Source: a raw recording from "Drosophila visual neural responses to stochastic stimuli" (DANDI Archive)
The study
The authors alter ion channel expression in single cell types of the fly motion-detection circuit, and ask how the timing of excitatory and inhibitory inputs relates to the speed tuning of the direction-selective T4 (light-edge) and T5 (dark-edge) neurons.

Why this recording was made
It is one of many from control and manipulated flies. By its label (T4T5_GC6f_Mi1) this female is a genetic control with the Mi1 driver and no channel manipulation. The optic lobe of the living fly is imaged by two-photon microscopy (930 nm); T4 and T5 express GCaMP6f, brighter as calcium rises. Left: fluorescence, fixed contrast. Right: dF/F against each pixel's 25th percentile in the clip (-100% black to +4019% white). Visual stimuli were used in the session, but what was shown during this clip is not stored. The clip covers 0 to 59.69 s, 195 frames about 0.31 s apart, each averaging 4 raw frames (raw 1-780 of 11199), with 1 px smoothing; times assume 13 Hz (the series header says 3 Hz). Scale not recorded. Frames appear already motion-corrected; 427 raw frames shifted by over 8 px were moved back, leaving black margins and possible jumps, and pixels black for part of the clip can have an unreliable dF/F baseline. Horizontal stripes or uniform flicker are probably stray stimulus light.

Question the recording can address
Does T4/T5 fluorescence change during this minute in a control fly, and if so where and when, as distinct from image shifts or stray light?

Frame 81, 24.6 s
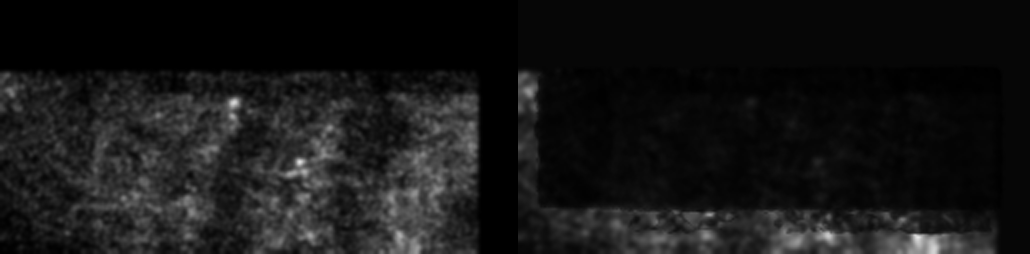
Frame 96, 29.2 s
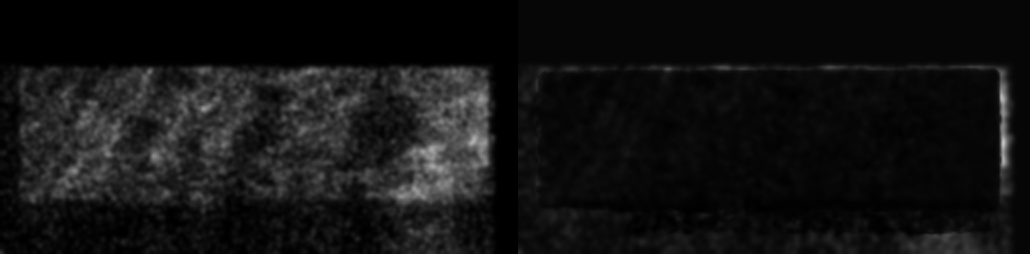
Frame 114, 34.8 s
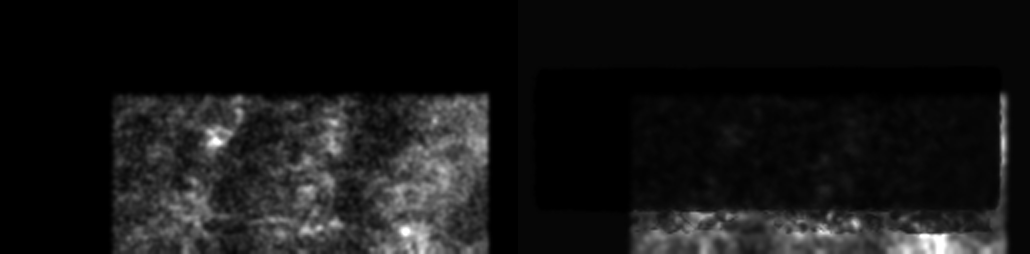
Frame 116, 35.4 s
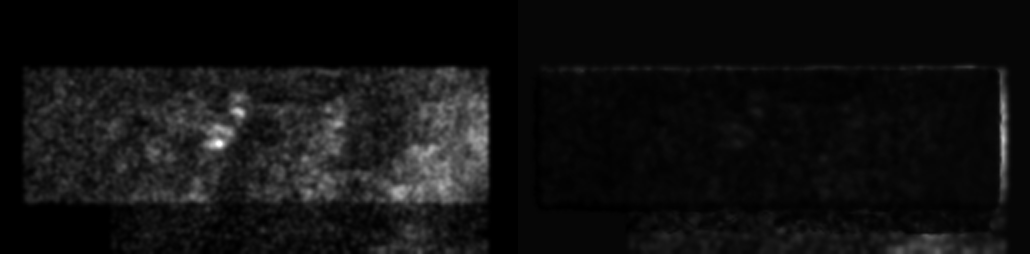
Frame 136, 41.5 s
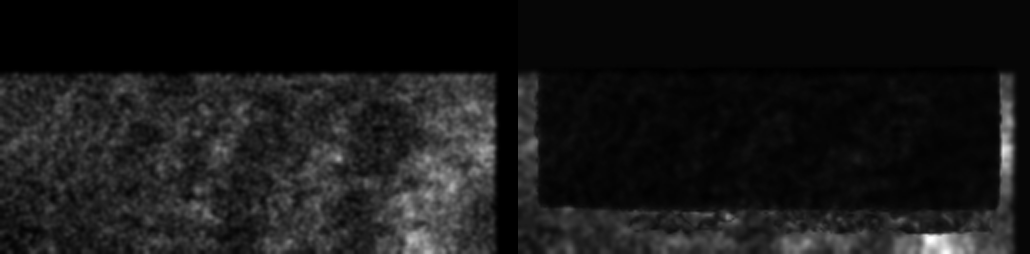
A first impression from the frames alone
The same strips respond to sweeps travelling in opposite directions. Frames: signal advances along both strips at 12-14 s and in the reverse order at 33-34 s, yet both strips brighten each time and the largest clump of the farther strip takes part in both. Established knowledge: a direction-selective layer should respond strongly to one direction and weakly to its opposite. The puzzle is why reversal does not silence the strips. Inference: the strips may be tuned orthogonally to the sweep, may hold mixed terminals, may be dendritic rather than terminal strata, or the stimulus may be one that T4/T5 answer without much direction selectivity, such as a wide flash with a travelling onset. Another possibility is that different beads within each strip serve the two directions.

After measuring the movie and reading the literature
One strip answers sweeps in both directions
In one fly, two strips of motion-cell endings light up in opposite orders for two sweeps; one strip uses much the same spots both times, but only 5 of its 9 measured spots respond about equally, and similar patches turn up in some other flies.

First, what could not be tested: no stimulus log, no repeats of each direction and no raw frames are available, so tuning of single terminals was not measured. The same-direction control also failed in this fly: the response maps near frames 40 and 80 do not overlap (r -0.24). The cause of strip 1's behaviour is therefore inference.

What is seen is narrower than the title. Both strips brighten in both events, bottom to top near frame 40 and top to bottom near frame 108, with row slopes of -3.0 and +3.6 frames per 100 px. Bead onsets agree in three of four strip-event tests; strip 1 in the second event has the right sign but is not significant, and response centroids are mixed. On the unclipped panel, 5 of 9 beads of strip 1 respond about equally to both, against 4 of 13 in strip 2. Strip 1 bead ranks agree (rho 0.90), but shared visibility could give that. Strip 2 ranks do not (rho -0.05).

Could processing have made this? Four-frame averaging limits timing to 0.31 s but cannot reverse an order spanning several frames. In-plane misregistration is unlikely, since background and strip move together. Clipping did inflate my earlier count, from 4 of 10 to 7 of 11. Missing raw frames around 108-109, black margins, a per-pixel baseline and focus change could all alter amplitudes, and are not excluded.

The other movies point to a stimulus that reverses. Slope signs agree in 5 of 5, clearly for both events in 2 of 5. Time courses align in 3 of 5 and fail to in 253 and 544. Opposite sweeps occupy separate areas in 3 of 5, with hot spots mostly one-sided in all five. This fly is not unique: windows as balanced as strip 1 occur in 3 of 5, mostly in 253 (20 of 153), where a patch answers both, and in none of 083 and 882.

T4 and T5 endings are sorted by preferred direction into layers, and layer content varies with depth (PMC8769539, the nearest paper opened). Differently tuned endings sharing one optical volume is the likeliest account of strip 1 (about 50%, untested); tuning across the sweep axis is next (about 30%). Truly weak selectivity is possible at about 4%.

The source paper could not be read. What remains new is one strip in one fly, of low interest.

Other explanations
Strip 1 tuned across the sweep axis (about 30%). For: matched bead ranks; layers for orthogonal axes are known. Against: no clearly stronger strip 1 response in this minute, a weak test because the clip is short and clipped.

Focus change altering which beads are seen or how bright they look (as main cause about 5%; as a contributor, likely and not excluded). Frame similarity switches around both events, though only slightly on the right side alone.

In-plane misregistration stacking two layers (about 3%). Against: background and strip displacements agree.

Non-directional flash with a travelling onset (about 5%). Against: one-sided areas dominate in 083 and 882, and hot spots in all five others are mostly one-sided.

Truly weak direction selectivity (about 4%); not separable here.

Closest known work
Nearest: PMC8769539 (opened, passages). Same cells, indicator and terminals with ON and OFF edges; subtype content of layers A and B changes with depth, and a direction-selectivity index is computed per pixel for clustering. Differs: no strip answering opposite sweeps in the passages read.

PMC5582866 (opened, passages): four layers by preferred direction, null-direction suppression. Explains one-sided areas, not strip 1.

PMC5047565 (opened, passages): sublayers for cardinal directions, plus regions answering both a diagonal and a cardinal direction. Overlap of response regions, but not for opposite directions.

PMC4978522 (opened, passages): single T4 cells suppressed by null-direction sequences; different stimulus.

Left as new: only one strip in one fly with 5 of 9 beads balanced, cause untested.

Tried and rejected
Claim that this fly is an exception: withdrawn. On the unclipped panel, pixelwise r is 0.15 here against 0.16 in 253 and -0.07 in 544, and median |I| 0.40 against 0.44 and 0.40. Strong separation holds in 3 of 5 (905, 083, 882: r -0.52, -0.70, -0.84).

Clipped-panel results (r 0.58; bead comparison; 7 of 11) were replaced by unclipped ones.

Large plane switch from whole frames not relied on; small on the right side only.

As a same-direction control, near 40 against near 80 should overlap; in this movie it does not (r -0.24; 108 against 148, r -0.43), and the 80 event has no clear order here (rho -0.15). This control failed in this fly, perhaps because polarity and plane differ, so low overlap alone is not proof of direction tuning. It worked best in 905 (40-80 r 0.70).

